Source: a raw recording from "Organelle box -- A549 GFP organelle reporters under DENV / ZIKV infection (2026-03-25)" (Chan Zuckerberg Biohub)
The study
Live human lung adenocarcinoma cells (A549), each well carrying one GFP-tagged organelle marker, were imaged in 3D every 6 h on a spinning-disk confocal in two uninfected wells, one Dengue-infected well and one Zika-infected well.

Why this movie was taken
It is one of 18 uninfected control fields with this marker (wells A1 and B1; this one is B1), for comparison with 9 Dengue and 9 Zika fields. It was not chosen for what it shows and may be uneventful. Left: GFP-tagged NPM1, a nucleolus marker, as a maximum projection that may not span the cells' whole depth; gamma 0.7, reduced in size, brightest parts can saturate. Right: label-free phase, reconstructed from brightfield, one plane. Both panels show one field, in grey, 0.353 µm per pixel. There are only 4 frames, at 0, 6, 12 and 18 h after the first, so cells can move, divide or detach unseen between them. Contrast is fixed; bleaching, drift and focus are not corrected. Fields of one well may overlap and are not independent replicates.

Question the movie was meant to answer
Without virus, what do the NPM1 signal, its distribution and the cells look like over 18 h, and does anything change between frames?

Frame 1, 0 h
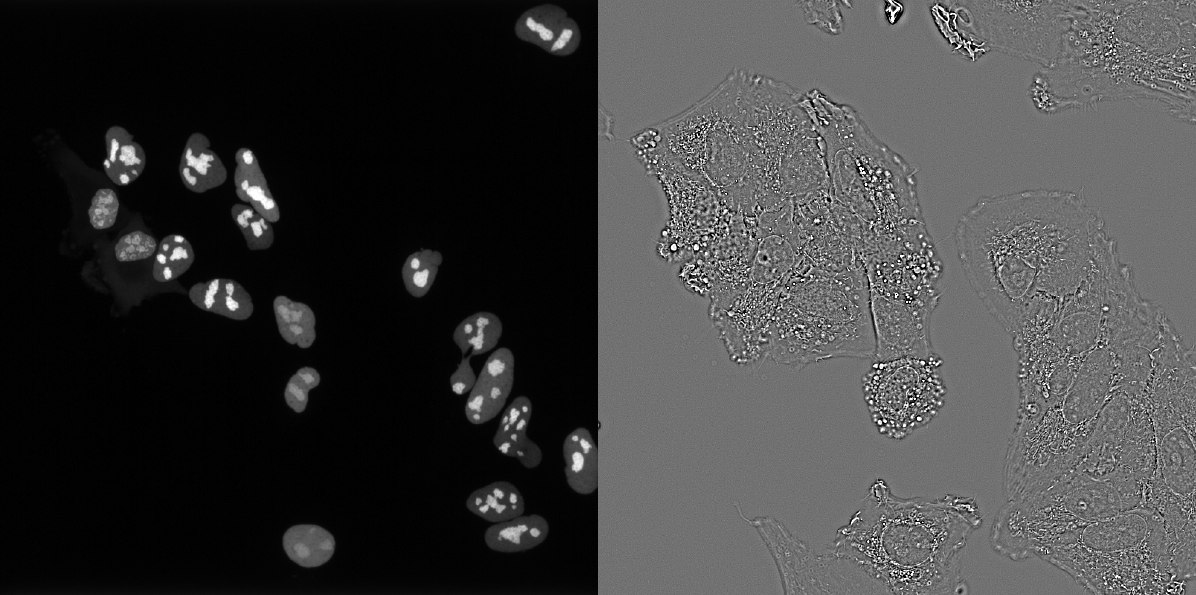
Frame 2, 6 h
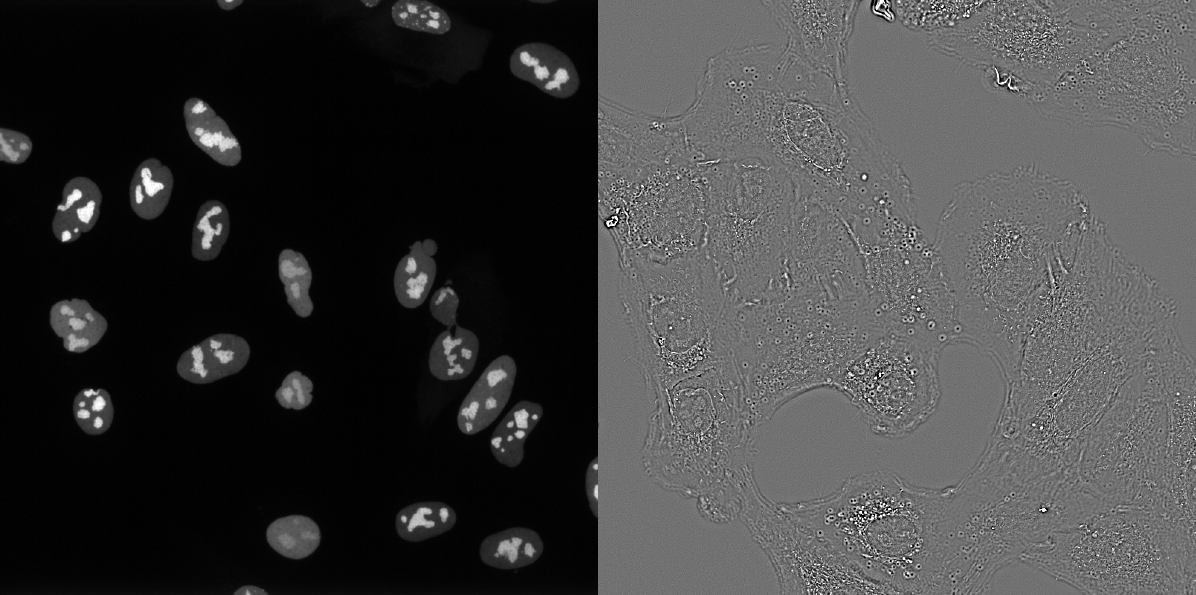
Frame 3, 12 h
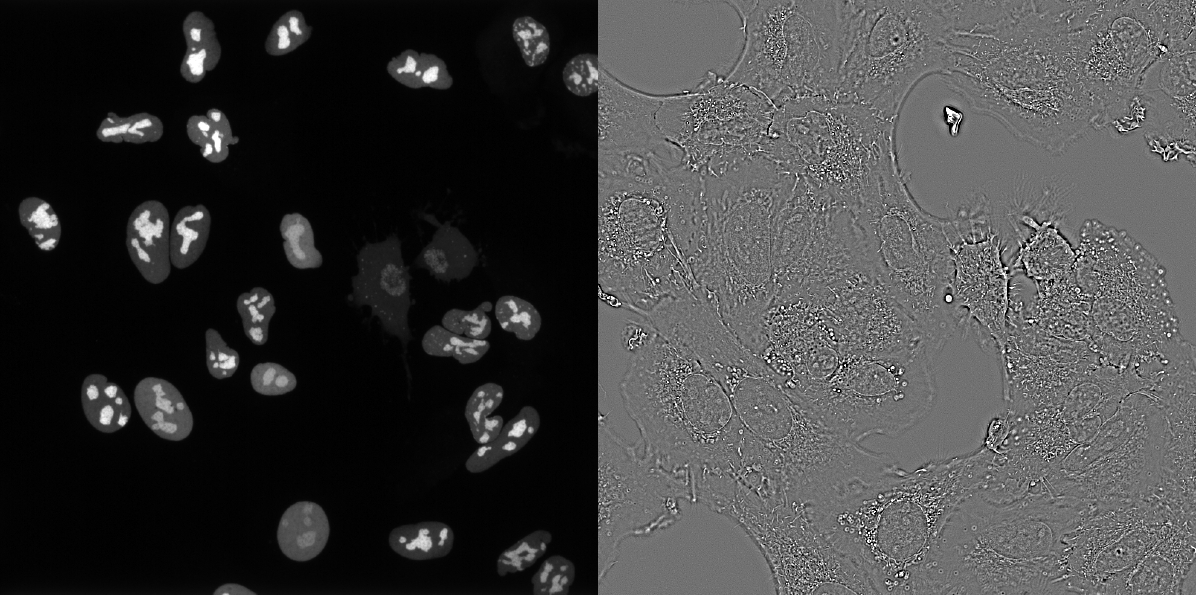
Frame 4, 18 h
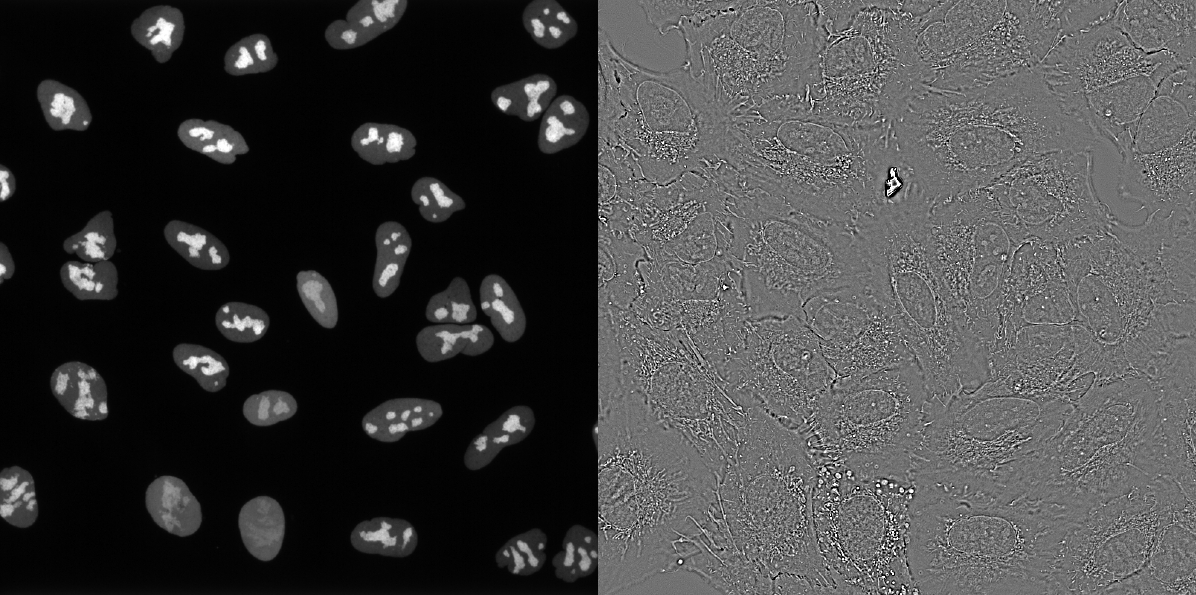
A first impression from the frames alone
Persistent minority with weak nucleolar NPM1 partitioning at normal total NPM1. Seen: a few nuclei hold nucleoli only about twofold brighter than a nucleoplasm that is itself brighter than usual. Neighbours imaged under the same conditions keep about five- to sevenfold contrast. Two probable successors keep the state across all four frames while their nuclei change shape and position. Total NPM1 is not raised, which argues against simple overexpression saturating the nucleolus. Inference: a long-lived state of low rRNA output, altered NPM1 oligomerisation or modification, or a different ratio of tagged to untagged NPM1. Duration over 18 h and occurrence without virus make it a confounder for reading infected wells.

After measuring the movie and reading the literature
A separate cell minority holds nucleolar NPM1 weakly
In 48 of 381 nucleus measurements (10 to 14 nuclei per time point across six films), GFP-NPM1 was only about twice as concentrated in nucleoli as in the rest of the nucleus, against about five to six times in the others; six such nuclei that could be followed for at least three frames stayed that way, but the cause is untested.

Untested first: the cause. The files show only GFP-tagged NPM1, projected and gamma-compressed, every 6 h. Line genotype, endogenous NPM1, rRNA synthesis and continuous lineages cannot be examined.

NPM1 normally concentrates in the nucleolus. In this uninfected field most nuclei do so strongly, while 15 of 77 observations, from about four or five cells, do so weakly. The reader's two island nuclei stay near a nucleolus-to-nucleoplasm ratio of 2 at all four times, and a third, round nucleus stays near 1.5 before falling to 1.3. The observation is confirmed.

Across six movies 48 of 381 observations are weak (13/78, 11/93, 10/96 and 14/114 by frame), with none between 2.6 and 3.0. Two components beat one in pooled data, in every frame, with a threshold-free measure and with relaxed filters. Total GFP is not raised. The nucleolus holds about 43% less and the nucleoplasm about 60% more, with a dark cytoplasm. A projection that missed planes could dim nucleoli but not brighten the nucleoplasm; clipping and gross defocus also fail.

The state usually lasts. Nineteen of 20 links that begin weak end weak, against about four by chance, and all six weak tracks of three or more frames stay weak. The class is clear in three of five other movies, and in each of the four wells, so virus is not needed; one field of the same well has none.

Evidence against a clean, fixed class should be weighed. Four of 166 links change class. One appears to be a normal nucleus entering a grainy, prophase-like state, so the metric catches some cell-cycle states; two in uninfected1_1 are mislinks or real switches. One nucleus is intermediate. Nucleolar area fraction is slightly lower (p=0.0004). Clustering is significant at 18 h but not at 0 h, and inheritance rests on one unseen division.

I favour an altered tagged NPM1 in part of the reporter line (about 50%), because partition within the class is nearly constant whatever the GFP level and phase contrast of nucleoli is not detectably different, though that test is insensitive. A long-lived endogenous state remains possible (about 27%). The nearest paper opened, PMC4786410, shows NPM1 without its oligomerisation domain spread through the nucleus and warns of mixing with wild-type NPM1. What is left as new is the discrete, mostly stable minority in an unstressed reporter line. The reader's low-rRNA inference is untested; the confounder warning for infected wells stands. Genotyping the tag junction in sorted cells, with endogenous NPM1 and 5-ethynyluridine staining, would decide.

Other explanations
1. Long-lived endogenous state (NPM1 modification or oligomerisation, low rRNA output, mild nucleolar stress). About 27%. For: oxidation or tyrosine phosphorylation sends NPM1 to the nucleoplasm (PMC5133708, PMC13663732); possible switches in uninfected1_1. Against: discrete near-constant ratio, area fraction and phase contrast near normal. Untested: rRNA output, endogenous NPM1.

2. Different tagged-to-untagged NPM1 ratio without a defective tag. About 12%. Against: equal total GFP, and ratio barely tracks total (rho 0.16). Untagged NPM1 was not measured, so it stays open.

3. Cell-cycle phase for the whole class. About 6%. For: the uninfected1_0 nucleus, and ragged nucleoli in two main-movie weak nuclei at 18 h. Against: six weak tracks of at least three frames, and compact nucleoli in most. It probably explains a few single hits.

4. Overexpression saturating nucleoli. About 2%. Total not raised.

5. Free GFP. About 2%. Cytoplasm no brighter.

6. Projection, focus or clipping. About 1%. Missing planes could dim nucleoli but would not raise the nucleoplasm by about 60%; edge sharpness is similar (0.317 vs 0.345); clipping affects only normal nuclei and would understate the gap. Exact ratios do depend on the projection and black point; raw stacks were not seen.

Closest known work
Nearest, opened: PMC4786410. mCherry-NPM1 lacking the oligomerisation domain is diffuse through the nucleus in Npm1-null MEFs, and the authors note that endogenous wild-type NPM1 can confound by forming mixed oligomers. Same: tagged NPM1 nuclear but poorly nucleolar. Left as new: an unplanned, discrete minority in a nominal wild-type reporter line, with residual twofold partition lasting up to 18 h.

Also opened at passages:
- PMC5383266: C-terminal mutant NPM localisation depends on endogenous-to-exogenous ratio; mutants go to cytoplasm, unlike here.
- PMC5133708: stress and glutathionylation move NPM1 to the nucleoplasm; induced.
- PMC13663732: tyrosine-phosphorylated NPM1 is mainly nucleoplasmic.
- PMC5838202: NPM1 oligomeric states in bulk HeLa.
- PMC11037917: lentiviral integration of a split-tag fragment makes heterogeneous lines; general lead only.

No opened paper or search hit described this minority in unstressed cells; the search covers openly licensed titles and abstracts only.

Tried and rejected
- One continuous distribution set by reporter level: rejected in pooled data, with a second metric, with relaxed filters, and in each frame.
- Clipping, defocus, bleaching or display scaling as cause: rejected within the limits of projected data.
- Free GFP: rejected.
- Post-mitotic cells as the whole class: they look different and were filtered, but 9 of 27 such nuclei do fall below 2.8.
- Virus as cause: the class is in uninfected wells A1 and B1.
- Granular cytoplasm as correlate: one cell only; B keeps its ratio whether granular and isolated or spread in the sheet.
- Claim that nucleoli are wholly normal: dropped; area fraction is slightly smaller and the phase test is weak.
- Claim that inheritance is shown: dropped; one ambiguous division, clustering significant at one of two time points.
- Claim that no cell changes class: dropped.

